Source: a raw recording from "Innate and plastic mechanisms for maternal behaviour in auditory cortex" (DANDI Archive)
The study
Mouse pups away from the nest emit ultrasonic distress calls, and virgin females can learn to retrieve them while co-housed with a mother and litter. The authors imaged calcium in excitatory or inhibitory neurons of female auditory cortex while playing pure tones, recorded pup calls, and calls made faster or slower.

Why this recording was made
It belongs to the set from pup-experienced (co-housed) virgins hearing pup calls morphed in tempo, i.e. with a changed interval between syllables. In vivo two-photon imaging, left auditory cortex, C57BL/6, excitatory neurons; a cell brightens as calcium rises with firing. The indicator is not named. The session label includes 61f, listed as a prototypical call; its other numbers are not explained. One grey panel, 232 frames about 0.26 s apart, 0 to 59.14 s, cut from raw frames 1631-1864 of 2020. Sound times are not stored, so no change can be tied to a call. Running mean of 3 frames (0.8 s), 0.6 px smoothing, fixed contrast, gamma 0.7, enlarged 1.5-fold; no motion or bleaching correction. Scale not recorded; the picture may be rotated or mirrored.

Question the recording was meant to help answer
How do excitatory neurons in an experienced female respond, if at all, to pup calls of different tempo?

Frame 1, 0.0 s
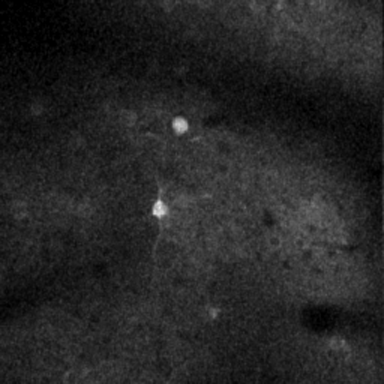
Excitatory neurons in this female's auditory cortex carry a calcium indicator, and the frame shows them in a sparse field with most cells quiet or only weakly labelled. When such a neuron fires, voltage-gated channels admit calcium, which typically rises in tens of milliseconds and clears over a second or so, so brightness is a slow, smoothed trace of spiking. These cells receive thalamic and local cortical input, held in check by inhibitory interneurons. The experiment asks whether, after living with pups, they respond to calls whose syllables come faster or slower than normal.

Two somata stand out. The lower one is angular and sends processes from opposite poles, probably dendrites; the upper one is round and evenly filled, with no process clearly attached in this plane. Their steady level cannot be judged from one frame: they could be firing, or they could hold much indicator or high resting calcium, as overfilled, unhealthy cells often do. A few other somata are barely above the diffuse glow, which probably comes from fine dendrites and axons and out-of-focus cells. Small dark discs are probably unlabelled cell bodies or nuclei, and the broad dark bands are probably shadows of surface blood vessels. This frame is the baseline for later changes.

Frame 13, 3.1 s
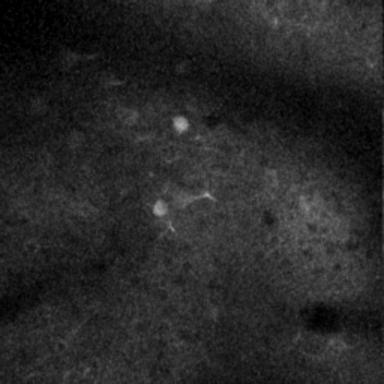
The lower neuron finishes a burst of firing here, and calcium then clears from its dendrites before its soma. The soma brightens to about 0.5 s, falls to roughly half by 2 s and keeps dimming to 3.1 s. As signal leaves the bases of its polar dendrites, the cell looks rounder. In other cortical pyramidal neurons, too, calcium signals rise and decay faster in dendrites than in the soma [PMC6974354], probably because thin processes have more membrane per volume. A change of depth is unlikely to be the cause, because the unlabelled dark discs, which are narrower than a soma, keep their places and contrast.

Other neurites light up in turn. A short one beside the upper soma flashes from about 0.5 to 2 s. By 3.1 s a branched process with a broad, tapering base appears, probably a dendrite leaving a soma just out of focus, together with a forked process below the lower soma. Since both rise while the lower soma dims, the forked process more likely belongs to that other neuron. The upper soma also dims slowly, so the first frame is not a resting baseline.

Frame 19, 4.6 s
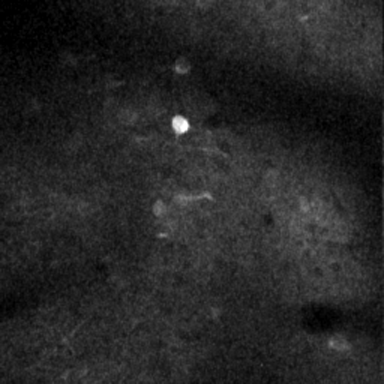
The upper neuron starts to fire in this interval, and its neighbour in the vessel shadow joins it. The upper soma roughly doubles in brightness between 3.1 and 4.1 s, dips slightly, then climbs again by 4.6 s, as two bursts with incomplete calcium clearance between them would give. A short stub appears at its edge, probably the base of a process filling with calcium. A patch on one side of the soma stays slightly dimmer, which could be its nucleus.

The neighbour rises from about 3.8 s as a dim ring with a dark centre, as expected when the indicator stays in the cytoplasm and out of the nucleus.

The broad dendrite brightens to about 4 s and then fades, probably a separate burst in its own neuron. Thin neurites on either side of the upper soma flash together at 3.3 to 3.6 s and may be parts of one process passing by. The lower soma goes on dimming on the same smooth course. Each cell follows its own timing in its own fixed place, which fits independent firing better than a common movement.

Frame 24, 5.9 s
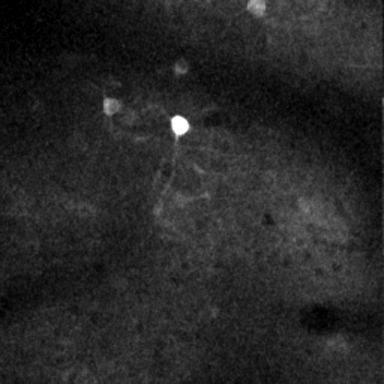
The upper neuron fires its strongest burst so far, and two other neurons fire within the same second. The upper soma exceeds the display range by 5.1 to 5.4 s. From 5.4 s its stub lengthens, and by 5.9 s it is a thin, curving process reaching toward the dim lower soma, as calcium from spikes spreading back through a dendrite would show it. Growth over this distance would take far longer. Overlap in one plane does not show that the two cells connect.

A soma to one side and another at the field edge both rise from about 5.1 s and peak near 5.9 s, and the side soma also shows fine processes. Their shared onset could reflect a common input, such as a sound, or chance overlap among cells that fire at many different times.

The lower soma and the broad dendrite meanwhile continue their own decays, so the cells do not exchange signal with one another. The neighbour in the vessel shadow holds a plateau. With the upper soma beyond the display range, further calcium rises and any nucleus are hidden.

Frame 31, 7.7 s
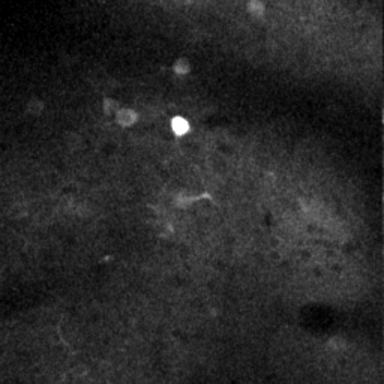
The upper neuron's burst lights up much of its arbor, which then clears while the soma stays high. At about 6.1 to 6.7 s branches run down from the stub and another thin process arches from the opposite side, so it is a neuron with several processes, probably dendrites. These fade together from 6.7 s and leave a faint stub, whereas the soma remains above the display range. Faster calcium clearance in thin dendrites would give this order.

Other neurons act on their own schedules. The side soma falls to half within about 1.3 s of its peak, with its fine processes lost early. A ring-shaped soma beside it rises steeply from about 7.4 s, its dark centre fitting a nucleus that excludes the indicator. This is a clear onset of firing. The neighbour in the vessel shadow steps up again between 6.4 and 7.2 s, and the broad dendrite brightens a second time by 7.7 s with a fragment below it. A small bright spot also appears far away. Several onsets fall close together, but sound times are unknown, so a call response cannot be claimed.

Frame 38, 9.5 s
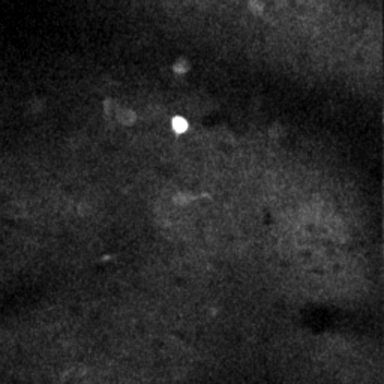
Several neurons clear calcium after separate bursts. The ring-shaped soma peaks at about 7.9 s and loses half its rise within a second, then lingers as a faint disc by 9.5 s. Its dark nucleus is harder to see as the cytoplasm dims toward the background. The broad dendrite peaks near 8.2 s and fades on a fixed outline, while the blurred swelling at its base dims less, so it is probably a dendrite joining a soma just out of focus. Branched fragments below it vanish by 8.7 s.

The small bright spot peaks at about 8.4 s with a long, thin process running from it, and a second neurite in the same region brightens with them. Because they rise and fall together, they are probably branches of one neuron whose soma lies outside the plane. The thin process disappears before the spot, as faster clearance in a fine neurite would give.

The neighbour in the vessel shadow reaches its peak at about 8.4 s and declines slowly. The upper soma still exceeds the display range, so its own decline may already have begun unseen.

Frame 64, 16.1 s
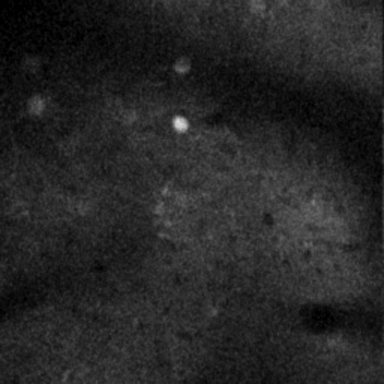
The upper neuron slowly clears calcium after its long episode of firing. Its soma leaves saturation in steps from its rim inward, is within the display range by 15.1 s and continues to dim through 16.1 s without moving, while its stub disappears. So slow a return suggests either spikes that taper off over several seconds or strong calcium buffering by a high indicator concentration.

Smaller events run alongside it. The ring-shaped soma settles to a low level, and the broad dendrite flickers weakly near 11 and 14 s before fading. The lower soma rises briefly to about 14.8 s and falls within a second. A bright spot on its upright dendrite follows, peaking near 15.4 s as the soma dims. It is strong for so small a somatic event, so it may be a local dendritic signal, though a crossing neurite could look the same. Fine neurites flash near the upper soma at about 15.1 s.

A soma far to the side rises from about 15.6 s, and the neighbour in the vessel shadow brightens with it. Both look like bursts of firing, with a fast onset in place.

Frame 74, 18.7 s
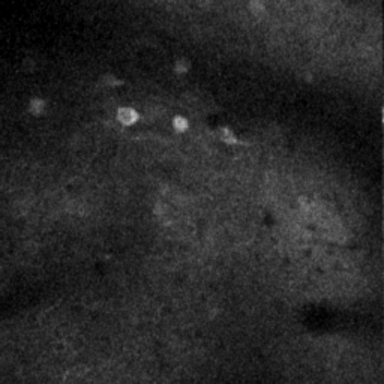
Neurons fire here in brief, separate episodes. The far soma and the neighbour in the vessel shadow reach their peaks at about 16.4 to 16.6 s, and the far soma then holds up with a second small rise near 18.4 s. A smaller soma at the far side appears abruptly at about 16.9 s as a ring, peaks near 17.4 s, loses half its rise within about half a second and has nearly gone by 18.7 s without moving or changing outline. A fast rise and slower decay fit calcium entering during spikes and then being cleared. Thin neurites below and beside the upper soma brighten together by 16.6 to 16.9 s and fade along fixed paths, so they probably belong to one process.

By 18.7 s a ring-shaped soma beside the upper soma, only faint at 18.2 s, brightens sharply, as does an angular cell with a tapering process on the other side. They may share input, sound-driven or spontaneous, or simply coincide.

The dark discs and nearby dim somata hold their places and shapes. Cells nearly invisible at rest can therefore seem to enter focus when they fire.

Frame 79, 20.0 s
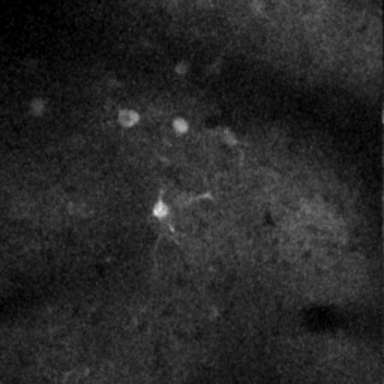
The lower neuron begins a strong burst of firing, while two others start to clear calcium. Its soma, only a blur at 18.7 s, rises from about 19.2 s and by 20.0 s is several times brighter, with a sharp outline, an upright process and finer branches below, probably dendrites filling with calcium from the same spikes. The cell has the position and shape of the lower neuron seen at the start, so it is the same neuron returning to activity after a quiet period in which it was nearly invisible.

The separate short, forked neurite brightens with it from about 19.5 s, beside a dim disc that is probably its parent soma. A thicker oblique process below the lower soma appears in the same moment. The two neurons are active together here, so the owner of that process cannot be decided from this interval.

The ring-shaped cell and the angular cell both peak at about 18.9 s and then fade in place, the angular cell to below two-thirds of its peak by 20.0 s. Their parallel rise and fall fits two brief bursts at nearly the same time.

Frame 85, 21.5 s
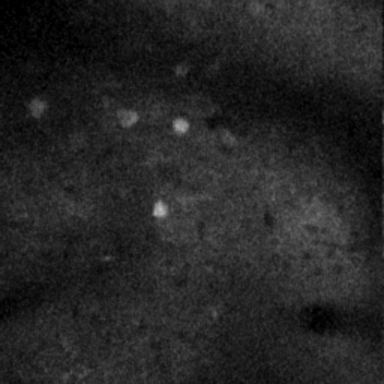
The lower neuron reaches the peak of its burst and then clears calcium, its dendrites first. The soma peaks at about 20.2 to 20.5 s, when its processes are clearest, and falls to just over half by 21.5 s in the same place. The lower branches are nearly gone by 20.7 s, whereas the upright one lasts as a stub until about 21.0 s. Thin dendrites, with more membrane per volume, would lose calcium in this order.

The forked neurite fades from 20.5 s together with the dim disc beside it, which supports their being one cell. The ring-shaped and angular cells continue their slow decays in place. As the ring dims, its dark centre becomes harder to tell from the cytoplasm.

Two new events begin. A faint soma in the vessel shadow and a thin process leading from it brighten weakly at about 20.2 s, then fade. The far side soma, after declining to about 21.0 s, rises again from 21.2 s, the start of another burst. The upper soma stays near its resting level, so these cells fire without it.

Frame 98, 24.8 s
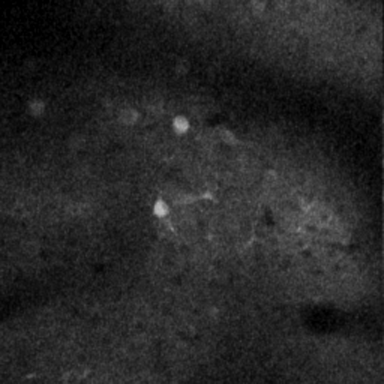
The lower neuron fires a second burst before its calcium has returned to rest. Its soma declines from 21.8 to about 23.3 s, then climbs from 23.6 s to a smaller peak at 24.3 to 24.6 s. Its upright process returns as a stub by 23.8 s, is clear at 24.1 to 24.3 s and has shortened by 24.8 s while the soma is still bright, so the dendrite again clears first.

An oblique process below the soma appears at 24.8 s together with the forked neurite to the side. Both are rising while the lower soma is already falling, so the oblique process probably belongs to the forked neuron rather than to the lower one. That neuron is beginning its own burst.

The far side soma peaks at about 21.8 to 22.0 s and then fades in place, a brief burst followed by clearance. The angular cell shows a small rise near 23.6 s. The ring-shaped cell keeps fading. A fine neurite lights up well away from the lower neuron by 24.8 s. With sound times unknown, none of these onsets can be assigned to a call.

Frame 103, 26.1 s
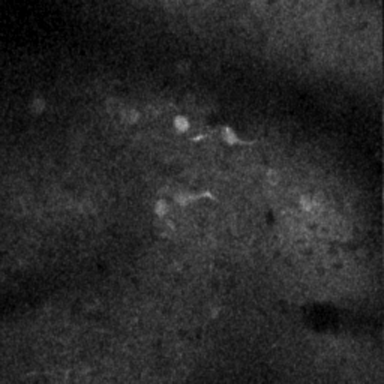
Activity passes from the lower neuron to the forked neuron and then to the angular cell. The lower soma falls steadily from 24.6 s and is a faint disc by 26.1 s, its calcium being cleared after the second burst. The forked neurite peaks at about 25.3 s, with its rounded, dim parent body and the oblique process below the lower soma bright at the same time. The oblique process outlasting the lower soma would be odd for that cell's own dendrite, but is expected if it belongs to the forked neuron.

The angular cell climbs from about 25.3 s and more steeply after 25.6 s, sharpening into a soma with a thin, curved sideways process, the same one that lit when it fired at 18.7 s. A separate neurite fragment between it and the upper soma appears at 25.6 s and brightens.

A faint ring-shaped soma farther away becomes clearer while neurites below it fade. The upper soma changes little. These staggered onsets look like separate bursts rather than one shared response.

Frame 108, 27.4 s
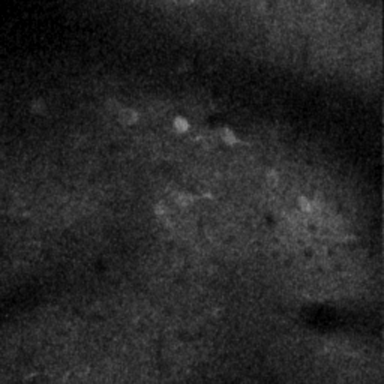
The angular cell completes a brief burst and clears its calcium. It peaks at about 26.4 to 26.6 s and has lost more than half its rise by 27.4 s, keeping its place and tapering outline while its sideways process shortens and weakens. A rise and fall over about two seconds on fixed outlines is what a short burst of spikes gives, and the thin process losing signal with or before the soma fits fast dendritic clearance. The neurite fragment between it and the upper soma follows nearly the same course and may be a branch of the same cell.

The forked neurite weakens more than its probable parent soma, which is expected if the dendrite clears faster or if the blurred body lies partly out of focus. A thin neurite above the lower soma comes and goes as that soma reaches a low level.

The ring-shaped cell beside the upper soma stays at a low, steady level with a faint dark centre. The upper soma holds nearly steady near its resting brightness, so the fading is not a general loss of signal.

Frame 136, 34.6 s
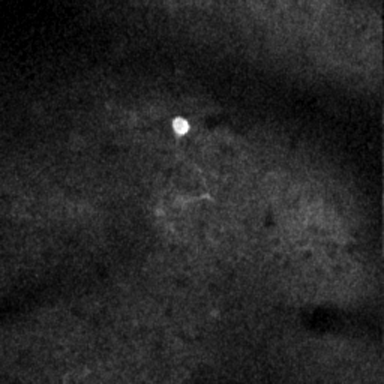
The forked neuron and then the upper neuron fire, with smaller events between. The forked neurite climbs from about 27.9 s to a peak at 28.7 s, together with its dim parent soma and the oblique process below. All then fade on fixed outlines over several seconds. At the same moment other neurites light up across the field and the upper soma rises modestly to 28.9 s, so this may be a wider burst of activity, though a brief small movement cannot be excluded. Other neurites flash at about 29.7 s. The angular and ring-shaped cells keep fading.

The upper soma shows another small rise near 32.5 s, and the lower soma a weak one near 33 s. Then, from about 33.8 s, the upper soma climbs to more than double by 34.6 s while most neighbours stay dim, a clear burst of firing. Its stub returns with a thin, beaded process, as calcium entering a dendrite would show. That process meets the forked neurite, which also brightens weakly. The overlap does not show which cell owns it or whether they touch.

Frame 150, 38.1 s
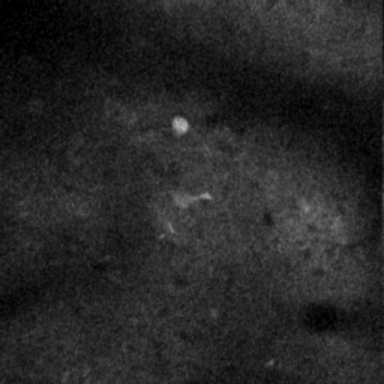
The upper neuron clears calcium after its burst. Its soma falls to about half of its rise within two seconds of 34.6 s and is still declining slowly toward 38 s, in the same place. The beaded process is lost by 35.1 s while the soma is still bright, as a thin dendrite clearing calcium quickly would be. The stub goes more gradually. Unlabelled discs and dark patches keep their positions throughout, so the fading follows the cell's own calcium rather than a change of plane.

The forked neurite also declines to near invisibility by 37.1 s. It then brightens sharply from about 37.6 s to 38.1 s together with the rounded body at its broad end and a short, forked process below, the same set that lit at 28.7 s. The upper soma does not brighten with them. The forked neurite therefore most likely belongs to the rounded body and merely crosses the upper neuron's process, and this paired rise is probably a burst in that partly out-of-focus neuron. The small bright spot in the lower part of the field flickers weakly near 37.5 s.

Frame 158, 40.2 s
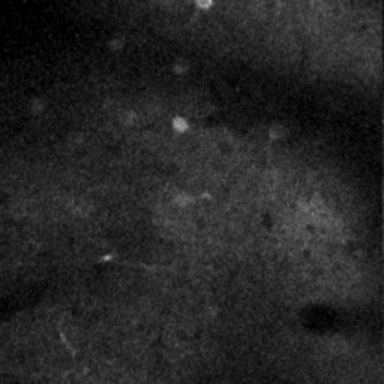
The forked neuron finishes its burst, and several other neurons start to fire one after another. The forked neurite peaks at about 38.7 s and then fades on a fixed outline, its rounded parent body dimming less and the fragments below fading with it. The upper soma stays low and shows no new burst.

The bright spot brightens in two steps, near 38.9 s and again to 40.2 s, with a long, thin process running from it and a second neurite nearby, the same three structures that lit together around 8.2 s. They probably belong to one neuron with its soma out of the plane.

Somata follow. The neighbour in the vessel shadow rises from 38.7 s, the far side soma weakly by 39.4 s, and from about 39.7 s a dim soma beyond the still-quiet angular cell. A ring-shaped soma at the field edge, not the one active at 5.9 s, appears abruptly from 39.9 s and gives the clearest burst, its dark centre fitting a nucleus that excludes the indicator. Onsets spread over more than a second argue against a single shared input, though a call train could recruit cells in turn.

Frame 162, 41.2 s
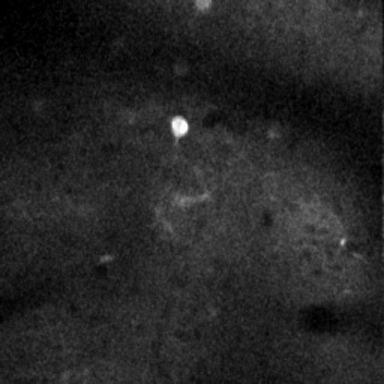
The upper neuron starts another strong burst of firing. Its soma is flat until 40.5 s, rises from 40.7 s and nearly triples by 41.2 s. Its stub reappears at about 41.0 s and lengthens by 41.2 s as calcium fills the base of the process. The same pairing of soma and stub accompanied its burst at 34.6 s. A faint dimmer patch inside the soma could be its nucleus, which slightly weakens the idea that indicator fills the whole cell.

The field-edge soma peaks at about 40.5 to 40.7 s and begins to dim. Its dark centre becomes less distinct, as calcium signal in out-of-focus cytoplasm or in the nucleus could cause. The long process trailing the bright spot fades before the spot itself, the usual order for a thin neurite.

The forked neurite and its parent body brighten slightly with a fragment beside them. A compact bright spot far to the side flashes from about 41.0 s, probably a neurite of another cell. The upper burst thus comes amid scattered activity, but nothing ties it to a particular call.

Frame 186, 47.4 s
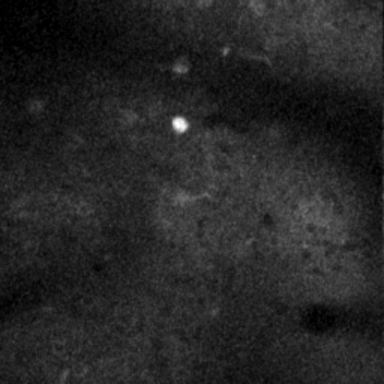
The upper neuron fires strongly enough to light its dendrites, then clears calcium over several seconds. By 41.5 s its soma exceeds the display range. At about 41.7 to 42.2 s branches run down from its stub and another thin process arches from the opposite side, along the same paths as at 5.9 to 6.4 s. The same arbor at the same places confirms that these are its own processes. They are lost by about 43.3 s while the soma stays high. The soma then comes back within range from about 45 s, dims, and has no clear stub by 47.4 s. Faster clearance in thin dendrites gives this order.

The forked neurite rises at about 42 s, partly where the upper neuron's process crosses it, and far more strongly at 45.3 s, after that process has gone. The second rise, shared with its dim parent body and the fragment below, is a burst of its own.

From about 46.9 s the neighbour in the vessel shadow rises, brighter on one side. A small spot and an arc-shaped neurite near it light together, probably parts of another cell.

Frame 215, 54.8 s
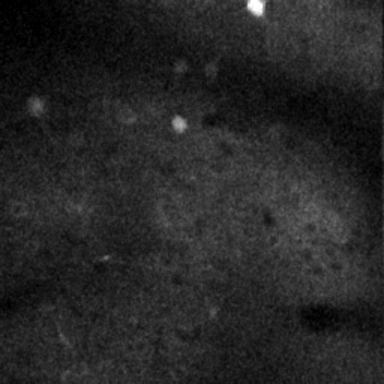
A neuron at the field edge fires two strong bursts in succession. Its soma, faint at 47.4 s, rises steeply from about 48.1 s, is very bright by 48.9 s and sags to about 50.9 s, then climbs again to a higher level by 52.5 s that lasts to 54.8 s. Its downward process lights with the first burst and again near 53 s. The same cell was active more weakly at 5.9 s.

A faint, teardrop-shaped soma in the vessel shadow brightens from 50.9 to 51.5 s together with the oblique process between it and the edge soma. That process also lit with the teardrop cell at about 20 s, when the edge soma was quiet, so it more likely belongs to the teardrop cell. Contact between the two is unproven.

The neighbour in the vessel shadow peaks at about 48.1 s and decays. The upper soma continues its slow clearance and the forked neurite disappears by about 49.9 s. A short neurite elsewhere flashes at about 50 s. The far side soma rises briefly near 49.2 s and again from 54.0 s to 54.8 s, two separate bursts.

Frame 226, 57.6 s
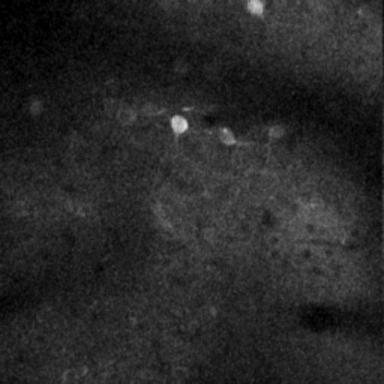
Several neurons around the upper soma start firing almost together. Thin neurites just above the upper soma appear first, by 56.6 s, and are strongest near 57.1 to 57.3 s. From 57.3 s the upper soma climbs to twice its resting level by 57.6 s with its stub restored. The angular cell, nearly invisible at 57.1 s, brightens at the same time with its sideways process. A dim soma beyond it rises through the same interval and gains a fine process. Onsets within about half a second could reflect shared input, and the early neurites might even be axons or dendrites of a cell that fires just before. Chance remains possible, since these neurons also fire alone.

The far side soma decays from 54.8 s to about 55.8 s and beyond, clearing calcium in place, while the bright spot and its neurite flash at about 55 s and fade. The field-edge soma falls steadily and comes within the display range, a slow clearance after its long bursts. The unlabelled discs keep their contrast, so no change of depth is needed to explain the rise.

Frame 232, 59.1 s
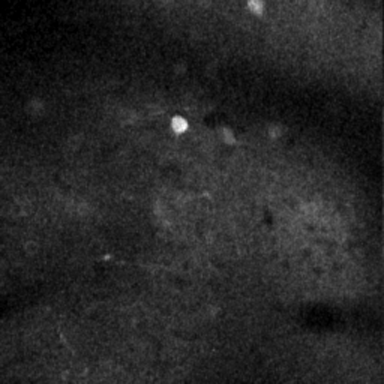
The upper neuron reaches the top of its burst and begins to clear calcium as the recording ends. Its soma peaks at about 58.1 to 58.4 s and has eased by 59.1 s while its stub shortens. The angular cell peaks slightly earlier, near 57.9 s, and falls to about half its rise by 59.1 s in place, its thin sideways process weakening before its soma, as fast clearance in a dendrite would give. The two cells began together but decay on their own courses, which leaves shared input possible and unproven.

The forked neurite lights again, from 57.9 s to about 58.6 s, and then fades. From 58.6 s the bright spot appears once more with its long, thin process and the second neurite nearby. They have lit as a set several times, so they are probably one neuron that fires repeatedly. The neurites above the upper soma fade, and the small ring-shaped soma at the far side reappears faintly. All of these return in their former places and shapes, as expected of cells that become visible only when they fire. None of it can be tied to a call.

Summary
Excitatory neurons in auditory cortex turn thalamic and local input into spikes. Spikes admit calcium, which brightens the indicator and is then cleared over seconds. Here a sparse set of cells, about a dozen somata and several neurites, fired in separate bursts, each rising within about a second and decaying more slowly in a fixed place. The running mean of 0.8 s stretches both phases. The tissue stayed at nearly the same depth: unlabelled dark discs narrower than a soma kept their positions and contrast throughout, while whole somata appeared and vanished. Movement of a small fraction of a soma cannot be excluded.

The lower neuron fired around 0.5, 20.2 and 24.5 s and was nearly invisible between. The upper neuron fired longest, exceeding the display range from about 5 to 12 s and 41.5 to 45 s, with shorter bursts near 34.6 and 58.2 s. In its strong bursts its dendrites lit at the onset and cleared while the soma was still bright. Other clear bursts came from the side soma and a field-edge soma at 5.9 s, the ring-shaped soma at 7.9 and 18.9 s, a small far-side soma at 17.4 s, the angular cell at 18.9, 26.6 and 57.9 s, a second edge soma at 40.5 s, and the first edge soma again at 48.9 to 54 s.

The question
This movie shows excitatory neurons firing while calls of altered tempo were being played, but it does not show that the calls caused it. Sound times are not stored, so no burst can be assigned to a call or a tempo, and there is no inexperienced female for comparison. Several cells started together, for example at 5.1, 18.3 and 57.3 s, yet such coincidences were no more common than expected if each cell fired independently. The activity is therefore compatible with sparse responses to calls, with spontaneous firing, or with both.

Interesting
1. The upper neuron's long bursts could be a learned sound response. In mice trained to attach reward to a sound, about 5% of layer 2/3 cells in auditory cortex answer that sound with prolonged bursts [PMC7459331]. Confidence is low, because spontaneous firing looks the same. Aligning its two long episodes to the call times, with repeats of each tempo, would test it.

2. The upper soma is almost evenly filled, with only a faint dimmer patch at times. After viral delivery, long expression can put indicator into the nucleus, a sign of an unhealthy cell [PMC4177405]. Yet this cell still shows large bursts, with a half-decay of about 2 s after the one at 34.6 s. Confidence in overfilling is low. A depth stack with a nuclear label would settle it.

3. Some active neurons lie mostly outside the plane. The forked neurite, its blurred body and the oblique process below the lower soma light together repeatedly, as do the bright spot, its long process and a second neurite. I am fairly confident that each set is one cell. A depth stack tracing the processes to their somata would test this, and would show whether counting only sharp somata underestimates the active population.

